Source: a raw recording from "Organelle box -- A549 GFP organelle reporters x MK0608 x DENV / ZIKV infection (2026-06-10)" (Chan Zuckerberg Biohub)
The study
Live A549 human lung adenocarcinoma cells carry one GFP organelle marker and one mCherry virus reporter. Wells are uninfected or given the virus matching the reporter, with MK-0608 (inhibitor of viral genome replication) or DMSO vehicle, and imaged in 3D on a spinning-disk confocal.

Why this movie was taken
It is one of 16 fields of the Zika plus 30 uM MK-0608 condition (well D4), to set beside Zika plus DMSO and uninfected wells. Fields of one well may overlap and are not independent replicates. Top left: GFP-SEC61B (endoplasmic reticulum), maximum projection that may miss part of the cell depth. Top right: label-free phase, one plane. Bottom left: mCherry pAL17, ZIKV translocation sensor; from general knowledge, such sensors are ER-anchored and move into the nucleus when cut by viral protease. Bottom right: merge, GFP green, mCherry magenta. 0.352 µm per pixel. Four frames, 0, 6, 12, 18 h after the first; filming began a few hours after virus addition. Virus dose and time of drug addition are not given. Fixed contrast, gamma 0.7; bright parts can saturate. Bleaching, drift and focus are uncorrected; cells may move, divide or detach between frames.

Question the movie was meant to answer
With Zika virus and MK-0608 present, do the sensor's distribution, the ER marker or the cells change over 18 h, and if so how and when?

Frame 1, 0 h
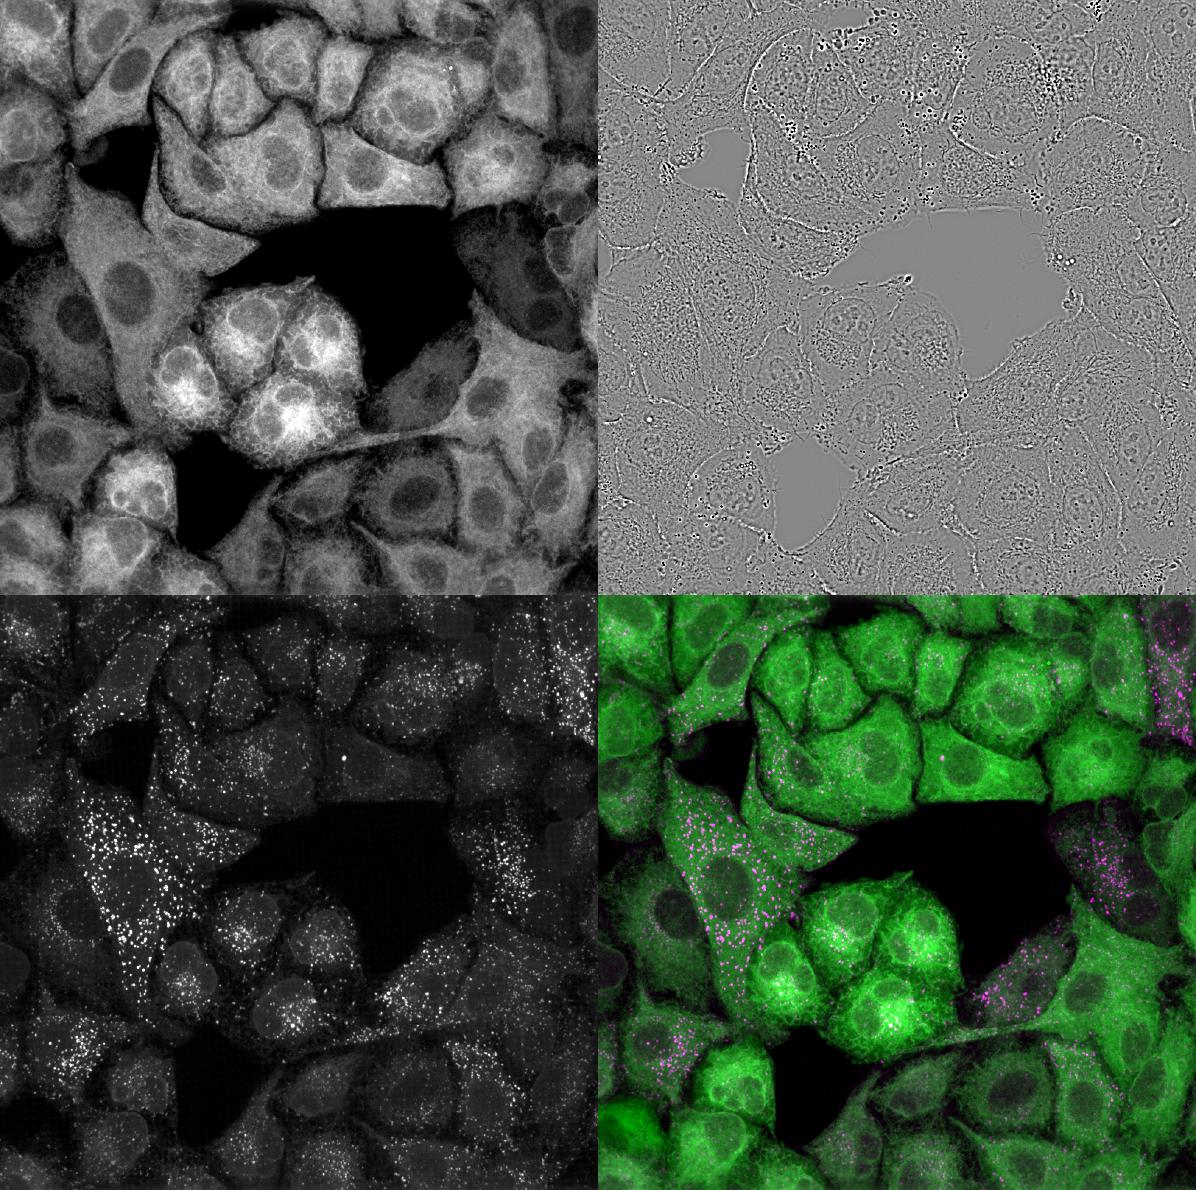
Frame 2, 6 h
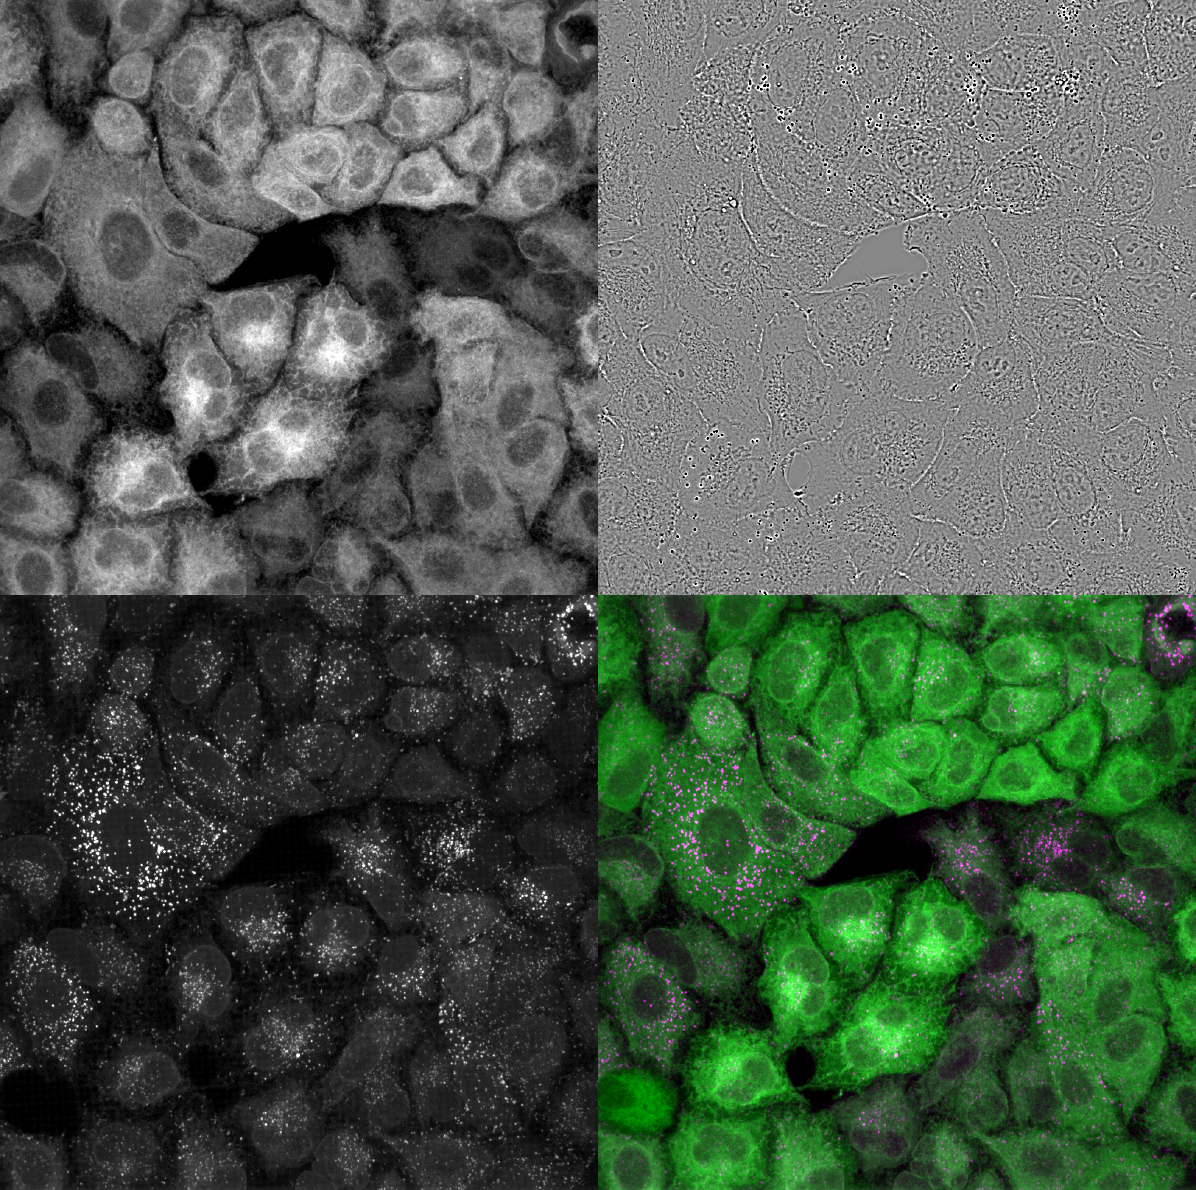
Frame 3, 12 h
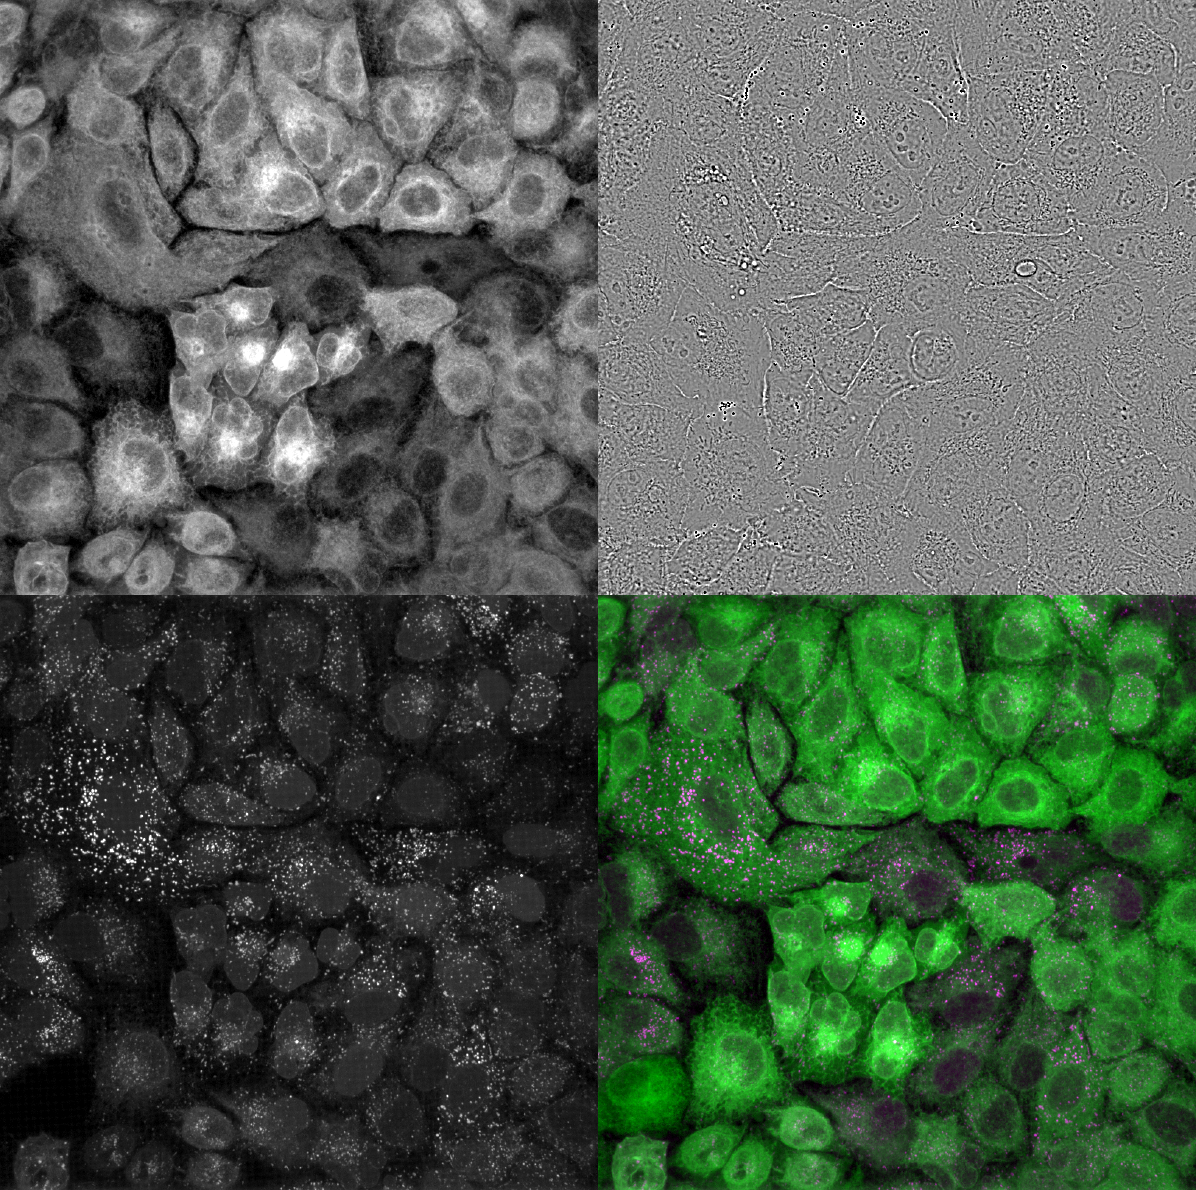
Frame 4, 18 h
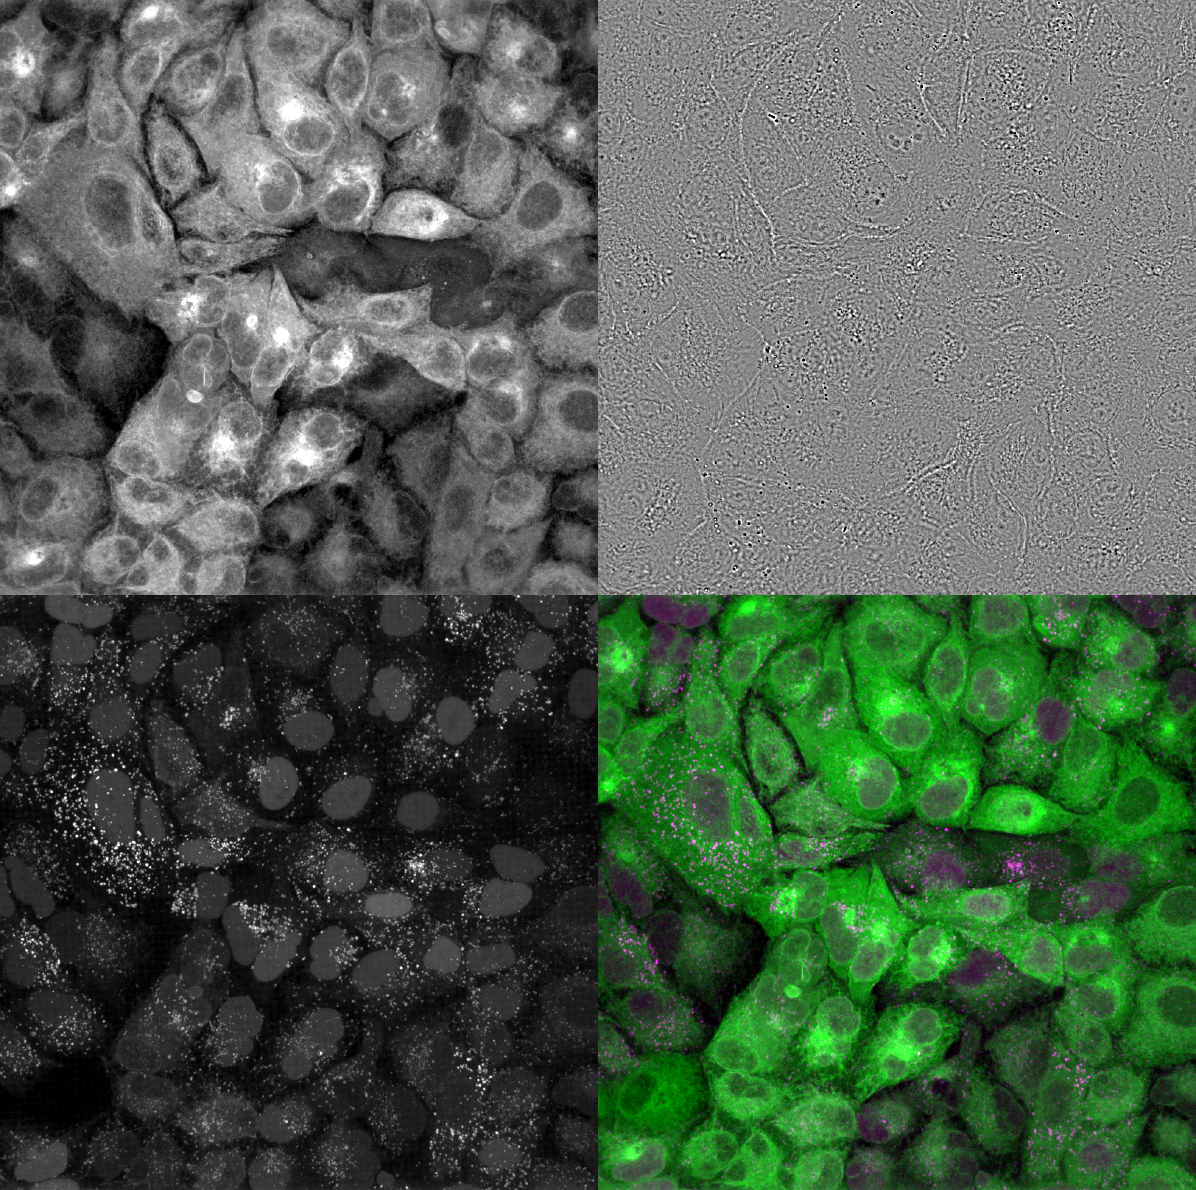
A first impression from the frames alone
Cluster cells may fuse or fail to separate after dividing, leaving a large multinucleate-looking cell with smooth ER. Seen: four compact cells (0 and 6 h) become about eight small cells at 12 h. At 18 h part of the same area holds larger territories, and in one of them several nuclear outlines lie in a smooth SEC61B haze with no clear boundary between them. Its nuclei hold less mCherry than many neighbours'. Inference: recent sisters may have fused or reopened incomplete cytokinetic bridges, which would be an unexpected fate during delayed infection. Flattening with overlapping edges in the projection could look the same. The reversal from many small cells to fewer large territories in 6 h is what makes it worth a look.

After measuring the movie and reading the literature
Apparent multinucleate cell is probably neighbouring cells overlapping
In one Zika-infected, drug-treated field, one patch that looked like a giant cell with several nuclei at 18 hours is most likely separate neighbours overlapping, one with a lobed nucleus; similar boundary-free neighbours are common in uninfected wells, so fusion is neither shown nor strictly excluded.

The deciding tests could not be run. The movie has no single z-planes, membrane label or frames between 12 and 18 h, so what follows concerns one patch in one field and stays short of proof.

The first reader suspected that recently divided cluster cells had fused or failed to separate. The appearance is there: at 18 h a smooth ER haze holds several nuclear outlines and no dark gap.

The supposed loss of cells is not. All eight cluster cells of 12 h have a positional match at 18 h; with five surrounding cells the count rises from 13 to 14. The matching is by hand-placed centres. Its weak point is the neighbour J, which could correspond either to the haze's south-west nucleus (8 px away) or to a new body just below (36 px). These two abut and look like halves of J, so J probably divided. If instead J became the lower body, the south-west nucleus could belong to C and a failed division would be possible.

Is there a boundary inside the haze? My ER-dip measure cannot say. It finds clear gaps, including C from J at 12 h (0.29), but gives 1.00 both for a true binucleate cell and for a visibly separate pair. In uninfected wells, 11 of 11 DMSO pairs lacking an obvious gap scored at least 0.81, and 8 of 10 MK-0608 pairs at least 0.85. Missing ER boundaries are ordinary in crowded A549 sheets. One C path dips to 0.75; the other does not dip.

Other signs lean towards two cytoplasms. The sensor dips on both paths (0.81, 0.90) where the binucleate gives 1.00. The sensor-to-ER ratio resembles C in most of the haze (0.15-0.16) and J's lineage at its west edge (0.11). This is weak: I chose regions after looking, the southern part is intermediate, and centres of single cells reach 0.16-0.18.

The low nuclear sensor is real: 52-73 in B, C and the south-west nucleus against 89-133 in six cluster-mates. C's margin is small, and its cytoplasm was already sensor-rich at 12 h. Later or weaker protease activity would explain this without fusion, but is untested.

Lobed nuclei predate the event here and occur, by eye, both in Zika plus DMSO and uninfected cells. Published flavivirus ER compartments fit the bright masses (PMC10754076); the nearest paper opened uses the same sensor logic (PMC9640912). I found no report of Zika-driven A549 fusion in a limited open search.

My verdict: overlapping neighbours with a lobed nucleus, about 75%; fusion 7%, failed division 8%. Projection alone could have produced the appearance. Z-planes or the archive's predicted membrane channel are the next check.

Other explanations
1. C fused with a J-lineage cell: about 7%. For: clear gap at 12 h, continuous haze at 18 h, intermediate ratios in the south, no GFP dip on one path. Against: non-uniform haze, mCherry dips. Recent, incompletely mixed fusion is not excluded.
2. Failed division, C's nucleus divided without the cell separating (J being q1 and the south-west nucleus C's): about 8%. For: q1 is a possible match for J, and C's several nuclear outlines would follow. Against: dearer assignment (293 against 265), C already bilobed at 12 h, the south-west nucleus and q1 look like abutting halves of J. A reopened bridge between C and J as fresh sisters is disfavoured: they were separate at 12 h. Real binucleate A549 cells exist without virus (one clear example, uninfected DMSO).
3. One cell with a strongly lobed nucleus and virus-altered ER, no overlap: about 10%. For: lobed nuclei, smooth-haze cells and bright bodies are plentiful by eye in the one Zika plus DMSO field. Against: low nuclear sensor here; lobed nuclei also uninfected.
4. Projection: the maximum projection, compressed contrast and 6 h gaps could have produced the whole appearance by hiding edges; this is the means by which the favoured reading works. A bright ring-like body and a straight line near (195,397) and (204,372) are unidentified.

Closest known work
Nearest opened: PMC9640912 (opened by keyword): ER-anchored reporter cut by flavivirus protease and imaged live with the ER. Same sensor logic; no passage on multinucleation returned. What is left as new: nothing established.
PMC10754076 (opened by keyword): Zika concentrates ER in perinuclear compartments; fits the bright masses, nothing on fusion returned.
PMC13517270 (opened by keyword): toroidal Zika ER compartment beside the nucleus, in SNB-19 and other cells; no multinucleate cells in returned passages.
PMC8699624, PMC13288479 (opened by keyword; abstract of the second includes A549): no match for lobed, indent, kidney or multinucle where searched.
PMC5303270 (opened by keyword): Zika causes supernumerary centriolar foci and impaired spindle positioning (abstract); no match for cytokinesis, binucle or fusion.
PMC6199859 (opened by keyword): staurosporine-made polynucleated A549 giants; untreated cultures lacked a significant fraction. Different cause.
PMC10766649 (opened by keyword): flavivirus cytoskeleton remodelling; not this.
PMC9093132 (abstract only): Zika mitotic catastrophe in neural progenitors; different cells and outcome.

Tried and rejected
GFP dip between nuclei as a test of fusion: rejected, since it gives 1.00 for the true binucleate and for visibly separate D-E.
Equal counts (nine and nine) as proof of no merger: withdrawn; with surrounding cells the count is 13 then 14, and J's identity is ambiguous.
My first count of ten uninfected DMSO pairs was wrong; it is 11.
'Raised cytoplasmic sensor' as a new property of the patch: withdrawn; C already had it at 12 h.
GFP bleed-through alone: unlikely, as similar GFP in G and H (420-425) carries 29-34 mCherry.
Drift: 12 to 18 h shift at most 1.2 px.
Automated nuclear counting not attempted; no multinucleate frequency measured in any condition.

